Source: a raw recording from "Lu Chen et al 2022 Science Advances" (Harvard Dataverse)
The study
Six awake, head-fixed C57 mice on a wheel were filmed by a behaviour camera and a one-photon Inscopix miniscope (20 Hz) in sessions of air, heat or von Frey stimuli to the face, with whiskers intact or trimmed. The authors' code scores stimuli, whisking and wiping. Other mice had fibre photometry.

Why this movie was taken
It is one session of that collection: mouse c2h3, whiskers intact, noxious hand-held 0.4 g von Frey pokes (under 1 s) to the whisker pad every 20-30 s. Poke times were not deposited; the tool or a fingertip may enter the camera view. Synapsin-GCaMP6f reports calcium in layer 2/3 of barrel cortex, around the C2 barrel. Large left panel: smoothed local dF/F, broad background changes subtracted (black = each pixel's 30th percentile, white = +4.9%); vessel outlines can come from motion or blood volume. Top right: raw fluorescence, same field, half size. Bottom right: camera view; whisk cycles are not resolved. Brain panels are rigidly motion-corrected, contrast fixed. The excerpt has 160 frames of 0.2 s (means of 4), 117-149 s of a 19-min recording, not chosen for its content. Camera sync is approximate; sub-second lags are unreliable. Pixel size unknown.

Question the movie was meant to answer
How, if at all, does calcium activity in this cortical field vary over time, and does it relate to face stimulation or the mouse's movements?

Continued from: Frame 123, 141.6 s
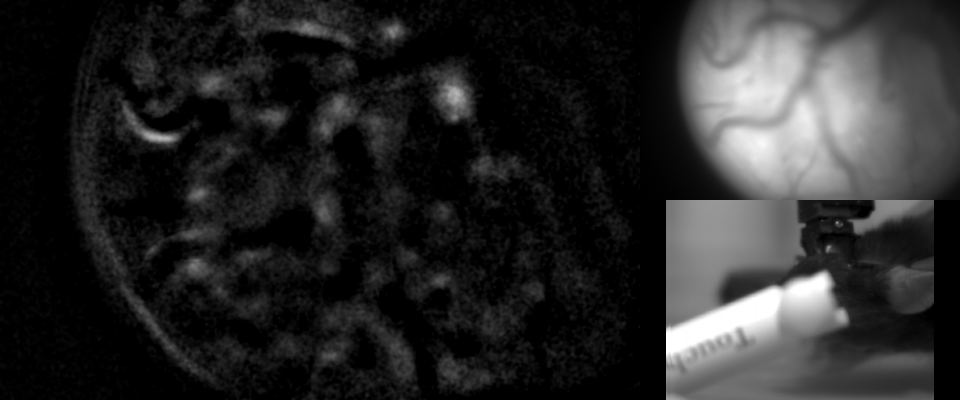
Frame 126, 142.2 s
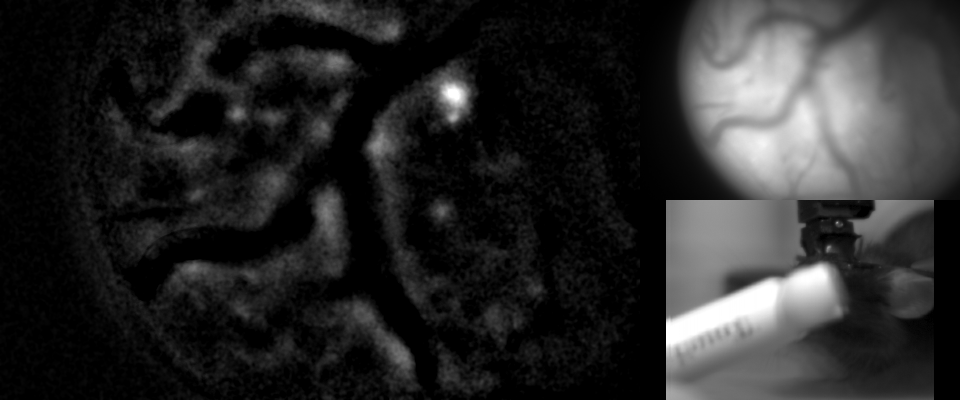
Layer 2/3 activity concentrates in the strong focus beyond the main trunk instead of spreading. Its core brightens until about 142.0 s and nearly levels off at 142.2 s, with a smaller spot attached below. These two match the positions of the early pair, so the same neighbours are probably firing repeatedly, more strongly this time. A weaker compact cell farther along the trunk strengthens, while the upper-edge cell that rose with the focus dims slightly and merges into a band beside the vessel.

The pial vessels darken along their whole branches over 0.6 s without displacement in the raw view. A blood-volume rise following the tool's arrival and the mouse's arousal or movement is plausible. The new vessel-side bands are probably largely subtraction effects.

The chest and back outlines shift from 141.8 s and the mouse clearly hunches at 142.2 s as the tool moves. In another mouse of this collection, the filament visibly bends against the face near 142 s, so a poke around now is likely, although contact is hidden here. The focus had been climbing for over a second by then, so it cannot be a response to that poke; earlier whisker contact, arousal or ongoing firing remain possible.

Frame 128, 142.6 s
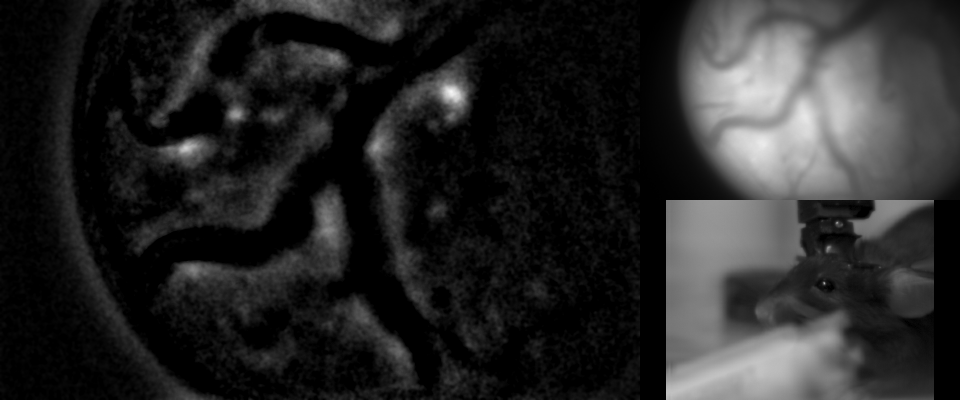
Layer 2/3 activity shifts from the strong focus beyond the main trunk toward a site beneath the upper-left vessel loop, while the field as a whole dims. The focus fades over 0.4 s and its attached lower spot loses definition, which fits easing spiking with calcium clearing. The weaker cell farther along the trunk fades too. The new patch brightens from 142.2 s and develops a core by 142.6 s, while the small spot between the loops persists. Because the patch borders a dark vessel, subtraction may create part of it.

Raw fluorescence falls about 6% everywhere within 0.4 s. The vessels are dark and still filling, so blood absorption probably contributes, as does falling calcium; the image moves too little to explain it. This is the opposite of the common rise at 121.0 to 122.4 s, so the two tool visits do not share one field-wide response.

The mouse's back arches by 142.4 s and the tool drops away, a sudden reaction much like the one at 121.8 to 122.2 s and about 20 s after it, which fits the poke schedule. By 142.6 s the eye is open and the nose exposed, with the tool below the chin and a blurred band across the muzzle. That band could be a paw or the moving tool, so a brief wipe is possible but unproven.

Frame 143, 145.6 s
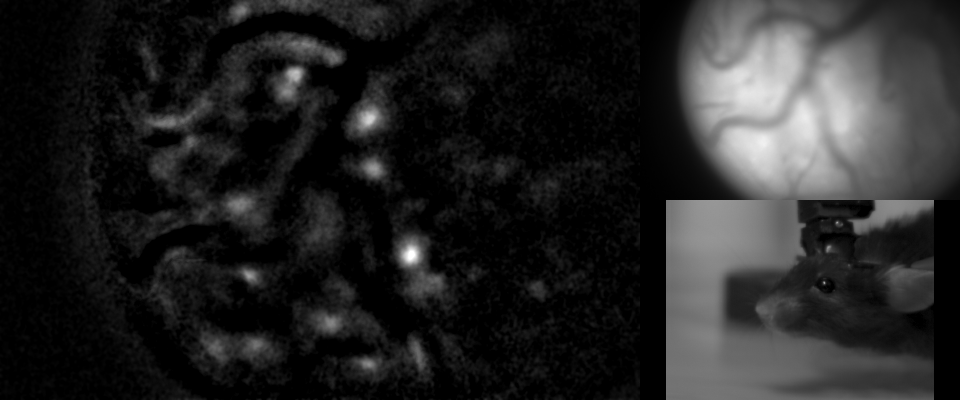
Layer 2/3 replaces the strong focus with a scattered set of active cells after the tool leaves. The focus fades into the vessel-side band by about 144.0 s, as its spiking probably eases. A compact cell beside the descending branch stands out by 143.6 s and climbs to become the brightest by 145.6 s, which suggests repeated firing. Several lower cells are visible by 144.6 s. Two cells beside the main trunk, close to the branch point and distinct from the early pair farther out, separate by 145.2 s along with cells inside the upper loop.

From 144.6 s the dark pial vessels regain brightness, probably as blood volume falls, and the bands beside them fade while raw fluorescence recovers across the field. The compact spots outlast those bands, supporting neuronal firing in the spots and subtraction effects in the bands, although vessel recovery may have unmasked some cells.

At 142.8 s a dark, blurred forelimb rises to the muzzle and covers the whisker pad, and by 143.0 to 143.2 s it is down again and the face is clear. This could be a brief wipe or a high step while hunched; one blurred frame cannot decide. The paws then shift beneath the chin, probably stepping. Recruitment spread over two seconds fits movement or arousal better than immediate touch, though a delayed response to a likely poke remains possible.

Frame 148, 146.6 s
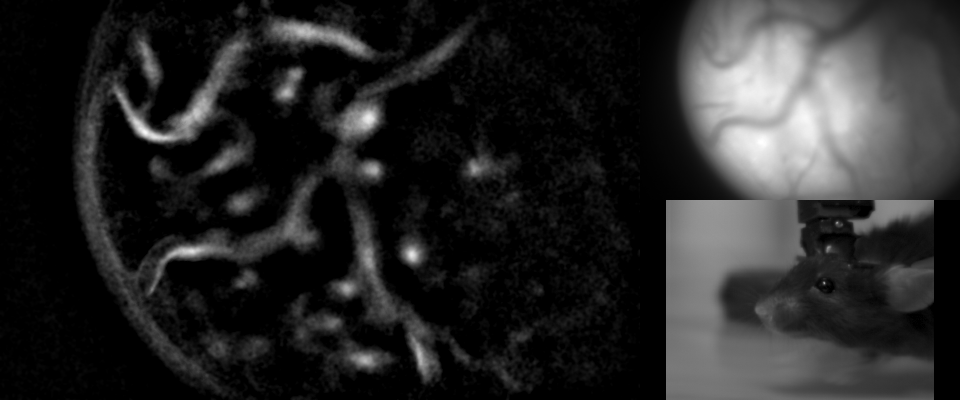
Layer 2/3 keeps most of its scattered ensemble active, with its members now diverging. The cell beside the descending branch dims steadily after 145.8 s, so its firing has probably eased, and several lower-left cells weaken too. The pair beside the main trunk persists. A site farther beyond the trunk rises from 145.8 s, is clearest around 146.2 to 146.4 s, then partly fades, suggesting a brief burst in one or two neighbouring cells. A small cell near the lower descending branch emerges by 146.0 s, and a lower cell climbs to more than twice its signal by 146.6 s.

Raw fluorescence rises about 7% across the field over the same second, which suggests broadly rising calcium during stepping that the local view subtracts. The pial vessels pass smoothly from dark to bright without obvious displacement in the raw view. Falling blood volume fits, and less absorption may add to the brighter field. Subtraction beside bright vessels could exaggerate some cellular fading.

A forelimb moves beneath the chin from 145.8 s, probably stepping, with no tool or wipe visible. Movement or ongoing activity therefore remains likelier than direct touch.

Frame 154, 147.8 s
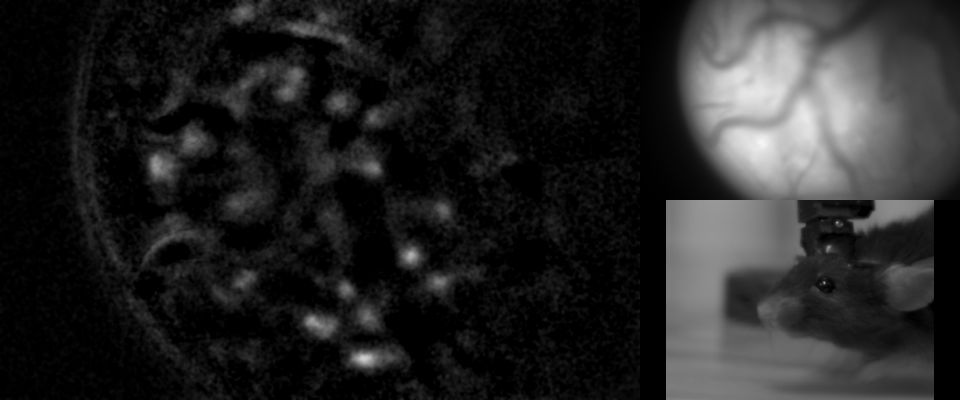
Layer 2/3 recruits another scattered group of cells while part of the earlier ensemble drops out. A cell beneath the upper-left loop strengthens from 147.2 s, and another at the loop's edge separates by 147.6 s. Two lower cells are bright from about 147.0 s, one peaking near 147.4 s, and two spots appear beyond the descending branch by 147.8 s. Meanwhile the pair beside the trunk, an elongated patch inside the loop and the site farther beyond the trunk fade, so their firing has probably eased. The cell beside the descending branch stays active.

The pial vessels lose their brightness over about 0.8 s, with some segments turning dark, and show no obvious displacement in the raw view. Raw fluorescence falls about 6% across the field at the same time, so renewed vessel filling fits better than rising neuropil calcium, and could dim the tissue too. Vessel fading could unmask nearby cells, but the earliest compact rises precede most of it, favouring local firing.

A paw blurs beneath the chin at 147.0 s, and a forelimb shows there by 147.8 s, probably stepping. Fine whiskers appear below the snout, but whisking is unproven. With no tool in view, movement or ongoing activity fits better than touch.

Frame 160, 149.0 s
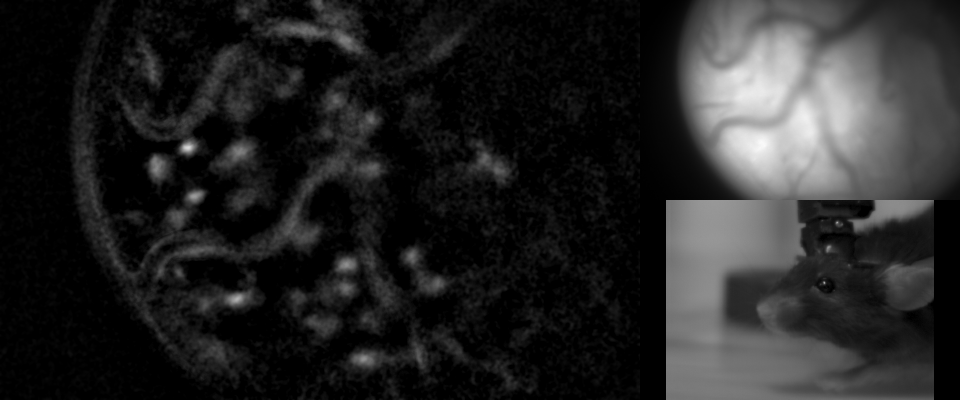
Layer 2/3 keeps reshuffling its active cells while the mouse shifts a forelimb. At the edge of the upper-left loop, a broad spot sharpens into a compact bright cell by 148.4 s, and a second small cell emerges below it and strengthens until about 148.8 s. A nearby patch and a lower-left cell also rise, and the site beyond the trunk returns by 148.8 s. The cell beside the descending branch and one beyond it fade, as their firing probably eases. These staggered changes again suggest separate local firing rather than one population response.

The pial vessels go from dark at 148.2 s to bright by 149.0 s, fastest at the end, while raw fluorescence recovers by about 3%. Their outlines do not shift measurably, so falling blood volume is the likelier cause; the paired lines along the lower branch could come from its changing width or from local tissue movement, and are not spiking.

The forepaw moves beneath the chin and looks planted by 149.0 s, probably a step. With no tool or wipe visible, ongoing or movement-related activity fits better than touch.

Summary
Layer 2/3 of barrel cortex combines whisker-pad touch with movement and arousal signals. Here a small, changing subset of its neurons was active throughout, with compact GCaMP6f rises that often lasted over a second, probably from repeated spiking. Seven or eight cells were active at 117.0 s. During the first tool visit (119.0-122.2 s), most established cells persisted, activity broadened at 121.2-121.8 s, and raw fluorescence rose about 8% across the whole field by 122.4 s, as the mouse abruptly hunched with both forepaws lifted. Cells then turned over singly as the mouse stepped (122.8-130.9 s). When it stopped, the whole field dimmed and few cells stood out (132.5-137.1 s). Activity resumed at 138.1-138.7 s, just after a brief whisker and wheel movement and before the tool returned. Under the held tool, one focus climbed from 140.9 s, levelled near 142.0-142.2 s and faded by about 144.0 s; the mouse hunched at 142.2 s. Scattered cells then kept exchanging activity until 149.0 s. Meanwhile the pial vessels swung between dark and bright without measurable displacement, probably through blood-volume changes.

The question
The movie answers this partly. Activity clearly varies, both as staggered changes in single cells and as field-wide swings in raw fluorescence that background subtraction removes from the local view. A relation to movement is supported: the field is dimmest and the cells fewest during stillness, although paler vessels, with less blood absorption, should then brighten it, and the field climbs again from 137.1 s around the next small movement. In other mice, layer 2/3 of barrel cortex is likewise more active during running with whisking than with whisking alone (PMC6565743). The number of visible cells also falls as vessels brighten, so the cell count alone is unreliable. A relation to the pokes is not established. The two hunches, near 121.8 and 142.2 s, probably mark pokes about 20 s apart, since the filament bends near those times in another mouse's sessions. But the whole field brightened around the first and dimmed after the second, the strong focus rose before the second and fell after it, and contact is hidden.

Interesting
1. The pial vessels darken fully near 121, 124, 128.9 and 142-144.6 s, stay pale during stillness, and follow limb movement by roughly a second. This fits blood volume following locomotion and arousal. I am fairly confident, since vessel contrast changes with little displacement and at fine and coarse scales alike. Test: add calcium-independent reflectance imaging, pupil size and wheel speed.

2. The site beyond the trunk that dominates at 142.2 s is the same one where a pair fired from 117.8 s, before the first tool entry, and where one cell peaked near 126 s with no tool. It is probably a frequently active site rather than one tuned to touch. I am fairly confident of the match in position, but not of what drives it. Test: align this site to all timed pokes, with sham approaches and movement-matched controls.

3. The field brightens around the first hunch but dims after the second. The second visit followed stillness and deepening vessel absorption, so brain state or blood could mask or change a common response; comparison sessions of another mouse show field-wide rises near both times. My confidence is low with two visits. Test: blood-corrected, poke-aligned averages across the 19 minutes, split by movement beforehand, and compared with trimmed sessions.

